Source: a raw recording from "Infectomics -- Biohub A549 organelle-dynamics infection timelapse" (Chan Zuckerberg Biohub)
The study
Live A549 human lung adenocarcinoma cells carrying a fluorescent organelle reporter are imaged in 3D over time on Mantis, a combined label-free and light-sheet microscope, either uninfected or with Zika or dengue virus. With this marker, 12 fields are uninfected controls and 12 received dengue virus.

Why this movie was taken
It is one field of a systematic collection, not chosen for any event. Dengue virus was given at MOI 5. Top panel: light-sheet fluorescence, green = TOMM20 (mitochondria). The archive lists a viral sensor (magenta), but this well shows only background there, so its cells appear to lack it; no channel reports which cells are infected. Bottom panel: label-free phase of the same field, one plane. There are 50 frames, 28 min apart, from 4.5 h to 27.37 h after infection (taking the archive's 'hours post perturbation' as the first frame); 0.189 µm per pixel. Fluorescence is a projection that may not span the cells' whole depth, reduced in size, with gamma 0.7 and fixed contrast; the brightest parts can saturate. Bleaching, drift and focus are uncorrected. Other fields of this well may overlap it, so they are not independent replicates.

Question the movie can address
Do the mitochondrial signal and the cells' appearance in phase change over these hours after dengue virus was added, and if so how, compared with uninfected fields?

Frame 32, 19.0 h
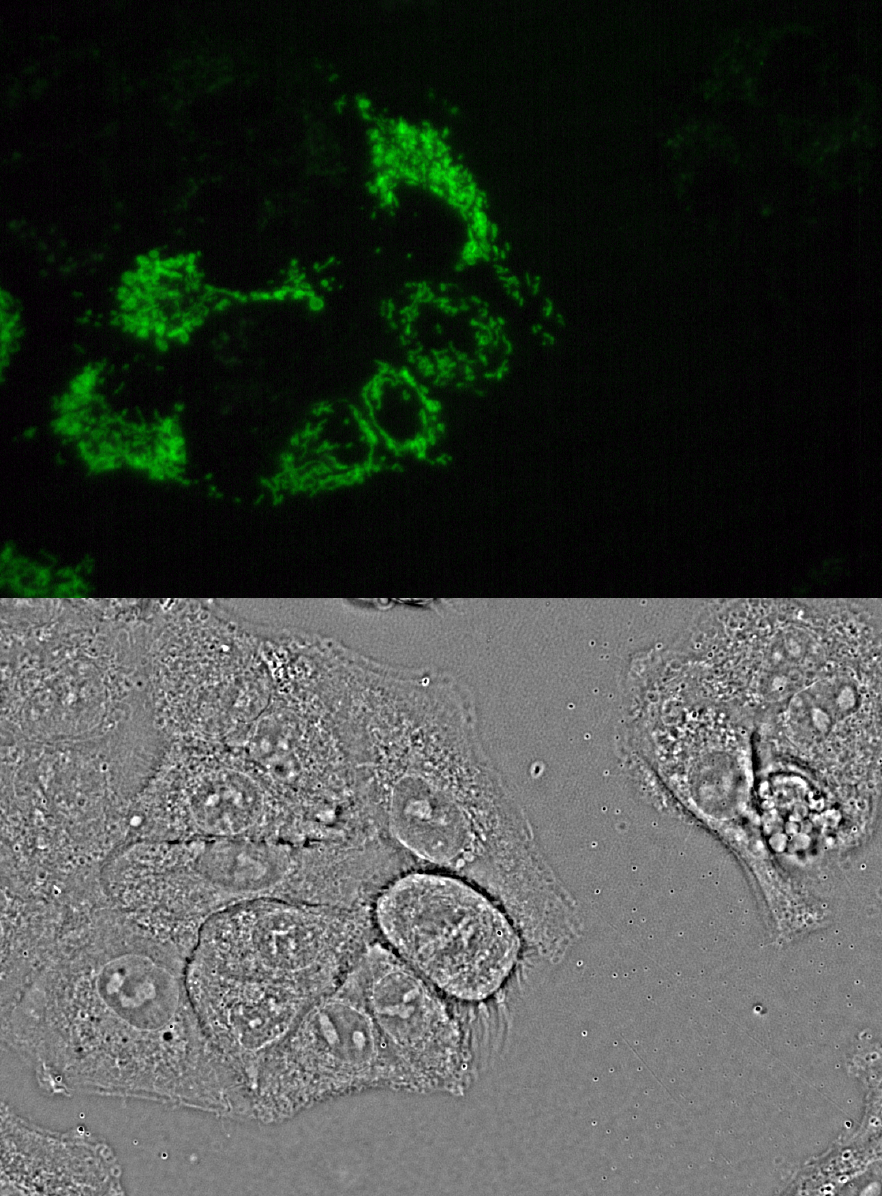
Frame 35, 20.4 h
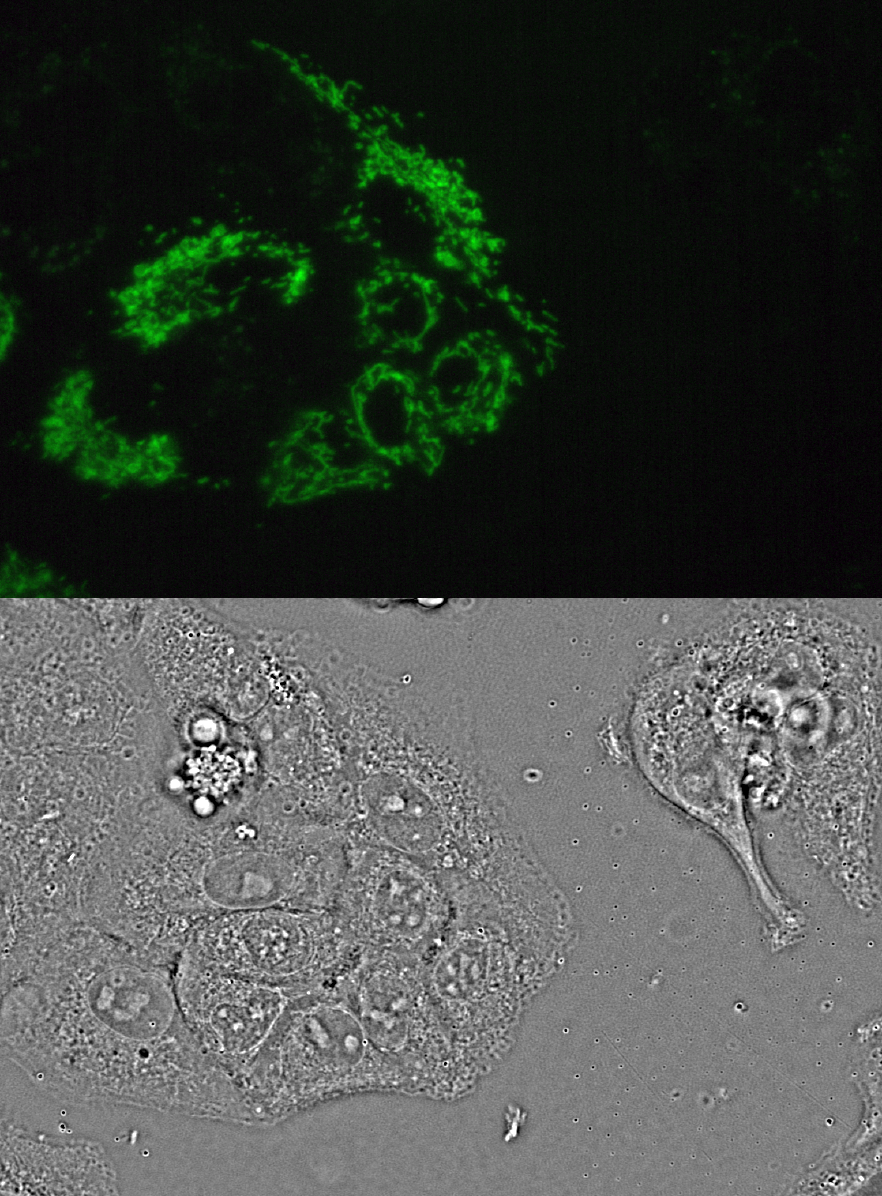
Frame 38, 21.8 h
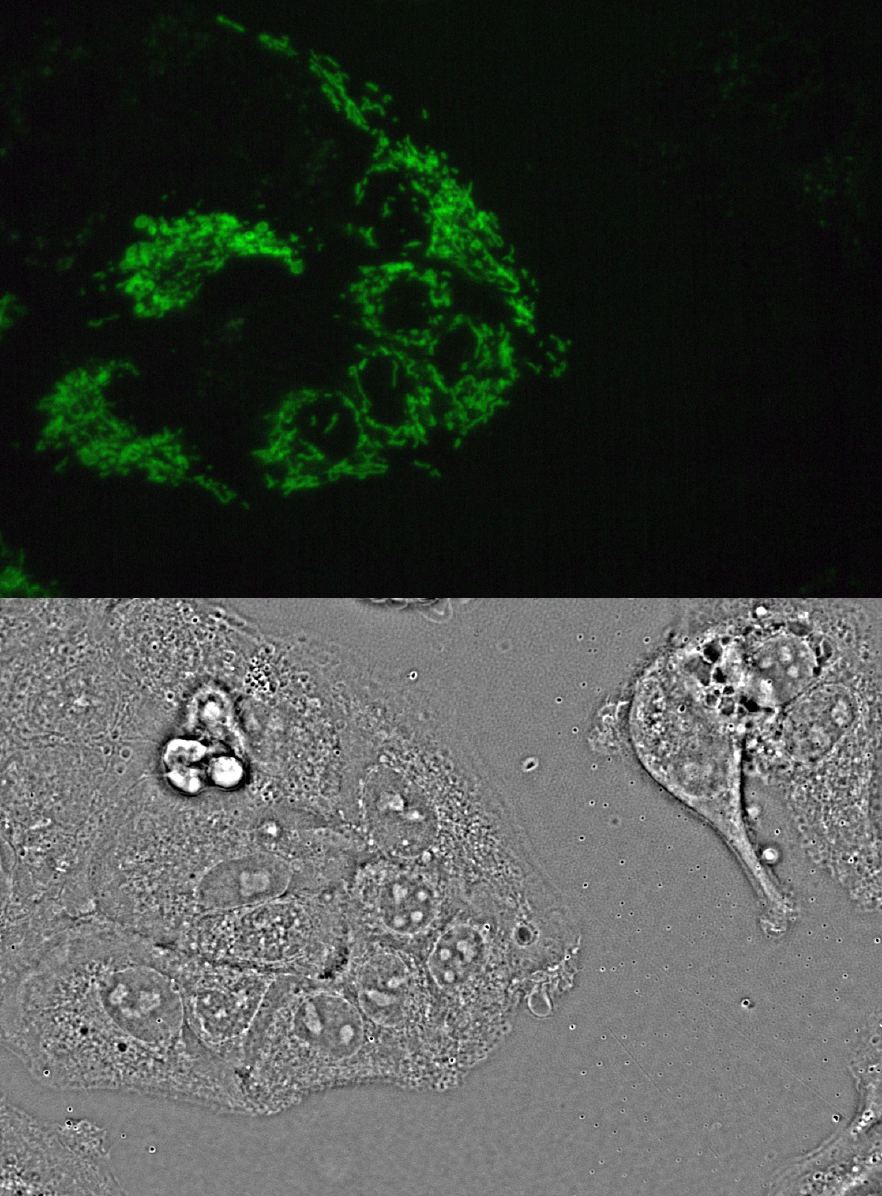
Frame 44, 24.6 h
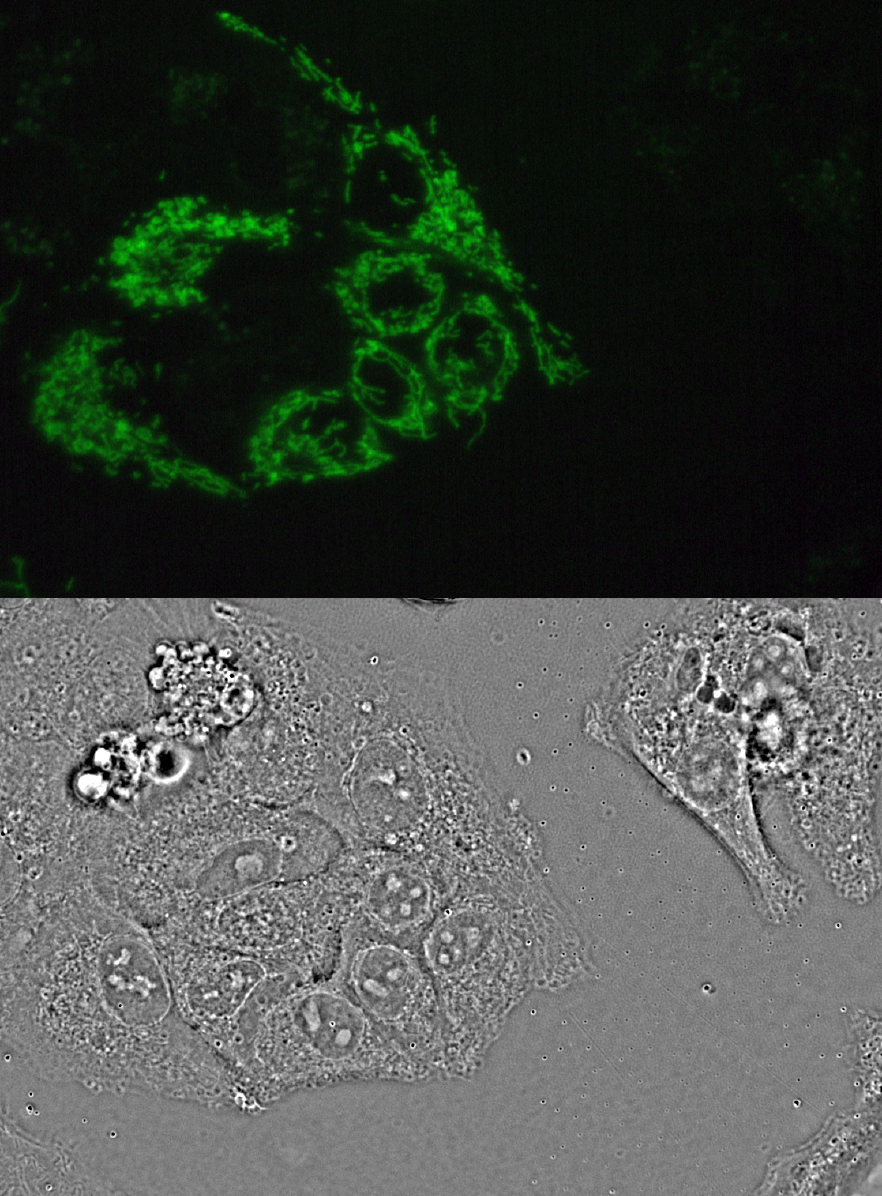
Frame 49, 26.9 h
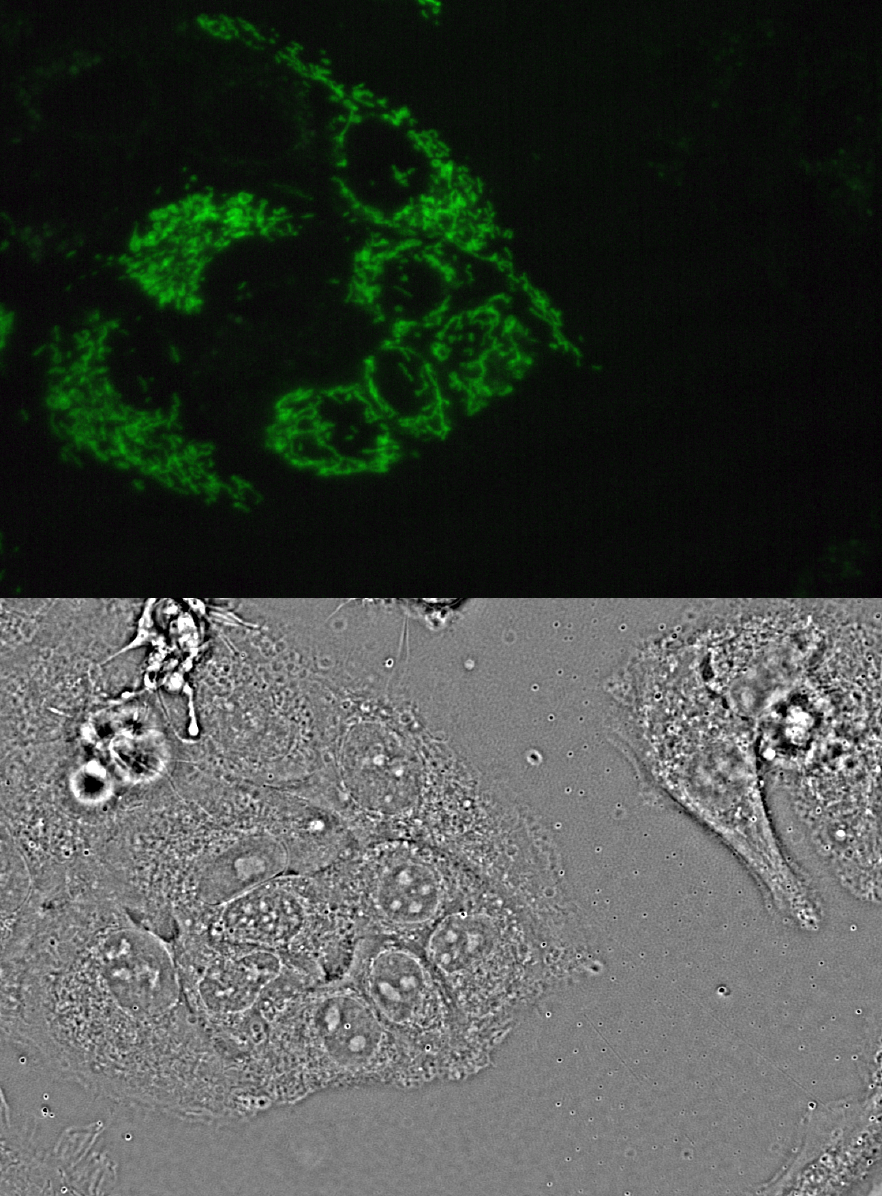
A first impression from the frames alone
Mitochondria rearrange around the nucleus as the neighbour dies, then become spheres and recover. Frames: the thin TOMM20 strand still joins two pools at 19.0 h. It is broken by 19.4 h, when the neighbour is a blebbing ball. By 19.9 h mitochondria arc along the corpse-facing side of the nucleus. Enlarged round bodies are prominent at 21.3-22.7 h, and rods and threads dominate again by 24.6 h. Knowledge: calcium or osmotic stress can make mitochondria round up reversibly, and dying epithelial cells can signal to neighbours. Inference: a dying neighbour may trigger repositioning and reversible shape change in a survivor. Simple expansion into the vacated space would explain the repositioning but not clearly the spheres. This is one cell, and a few round bodies are already present at 19.4 h.

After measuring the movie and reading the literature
Mitochondria shift after neighbour dies; spheres came earlier
In one cell, mitochondria moved to the other side of the nucleus as it spread beside a dying neighbour, but it had swapped sides earlier with no death beside it, and its swollen round mitochondria were present before the death and did not go away.

The tests that would show cause - killing a neighbour on demand, calcium and membrane-potential reporters, the full 3D stack - cannot be run here. The tests that can be run on timing, recovery and recurrence come out against the claim that a dying neighbour made the mitochondria round up and recover. Everything below on the survivor concerns one cell.

The survivor is a TOMM20-bright elongated cell squeezed between two neighbours. At 19.0 h the upper neighbour is still flat; at 19.4 h it is a blebbing ball. In that interval the survivor's edge advances and its thin mitochondrial strand is interrupted. Perinuclear mitochondrial signal on the corpse-facing side goes from 0.01 to 0.47, then 0.91 by 20.8 h and 1.00 by 21.8 h. This repositioning is real and sharply timed.

It is not peculiar to a death. The same cell held 0.89-0.99 of that signal on the same side at 7.8-13.4 h, then swapped to 0.01 by 16.2 h with no corpse beside it. One uninfected cell went from 0.93 to 0.07 around its nucleus, again without a corpse, though a neighbour divided. Spreading into freed space is the simplest reading, and neighbours crawling towards an apoptotic cell is established. That spreading drives the swap is inferred.

The round bodies are genuine: an isolated one is about 2.5-2.8 um wide, with a brighter rim in two frames. But a similar rimmed body stands alone at 13.4 h, and others are seen at 8.7, 18.5 and 19.0 h, before blebbing. In a count with frame identity hidden, bodies were present in 2 of 7 patches before the death, 4 of 7 at 19.9-22.7 h and 6 of 7 at 23.6-26.9 h. So there is no recovery. Against my reading, the five patches from 7.8-17.1 h held none, and both positive early ones were from 18.5-19.0 h. A rise starting within an hour of visible death is therefore possible, and a signal before blebbing is not excluded. One flawed detector also peaks just after the death; a size index shows no clear pulse.

Elsewhere, 0 of 2 bright cells beside a fresh corpse developed such bodies. An uninfected field has occasional smaller ones, not counted. Their origin cannot be told: no sensor reports infection here. Projection could fake crowded bodies or the strand break, but not the isolated bodies or the side swap.

The archive has no paper and a search found none. Verdict: repositioning confirmed but ordinary; death-triggered spheres with recovery not supported.

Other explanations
1. Death signal (calcium, osmotic, ATP) makes spheres, then recovery: ~3%. Against: bodies at f31-32 precede blebbing; 6 of 7 late patches still have them; 0 of 2 other corpse neighbours.
2. A signal from the neighbour before visible blebbing raised the number of bodies, without recovery: ~5%. For: 0 of 5 hidden patches at f8-28, then both at f31-32. Against: isolated bodies at f10 and f20; 0 of 2 elsewhere.
3. Death signal moves mitochondria independently of spreading: ~4%. For: timing. Against: corpse-free swaps.
4. Dengue stress, light exposure or reporter over-expression makes the bodies: cannot tell. No infection sensor in this well; control cells show occasional smaller bodies, not counted.
5. Focus or projection alone: ~6%. f41 is soft. Overlap in projection could merge threads into apparent bodies in crowded areas and could break or join the strand, but not the isolated rimmed bodies or a full side swap.
6. Engulfed corpse fragment: a bright phase fragment moves over or into the cell from f35, but not at the isolated TOMM20 body at f39-40.

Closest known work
Nearest: PMC7810754 (opened at passages). MDCK neighbours of an apoptotic cell extend lamellipodia and close the site, crawling towards it at low packing. Same: a neighbour spreads into the dying cell's space. Differs: actin and adhesion; the returned passages do not discuss mitochondria. Left over: only the accompanying nucleus-mitochondria side swap, in one cell and seen without a corpse too.
PMC5320486 (opened at passages): spherical mitochondria after H2O2 or 6-OHDA, Drp1-dependent, preceding caspase-3 activation. Same: spheres. Differs: chemical stress and cell type; here the cell survives to the end.
PMC12377718 (excerpt only): hypoxia-linked lasso and donut mitochondria in gastric cells.
PMC10837083 (abstract excerpt only): epithelial efferocytosis; relevant only to the fragment.

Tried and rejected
Template-match detector marked threads and dots. First Hessian script failed. Hessian detector missed obvious large bodies at f38. Granulometry incompletely validated. The hidden count is one observer, 21 patches of one cell, and patch content may partly reveal the epoch; patches were not matched for area. Could not be run: infection status, calcium, membrane potential, 3D shape, laser killing.

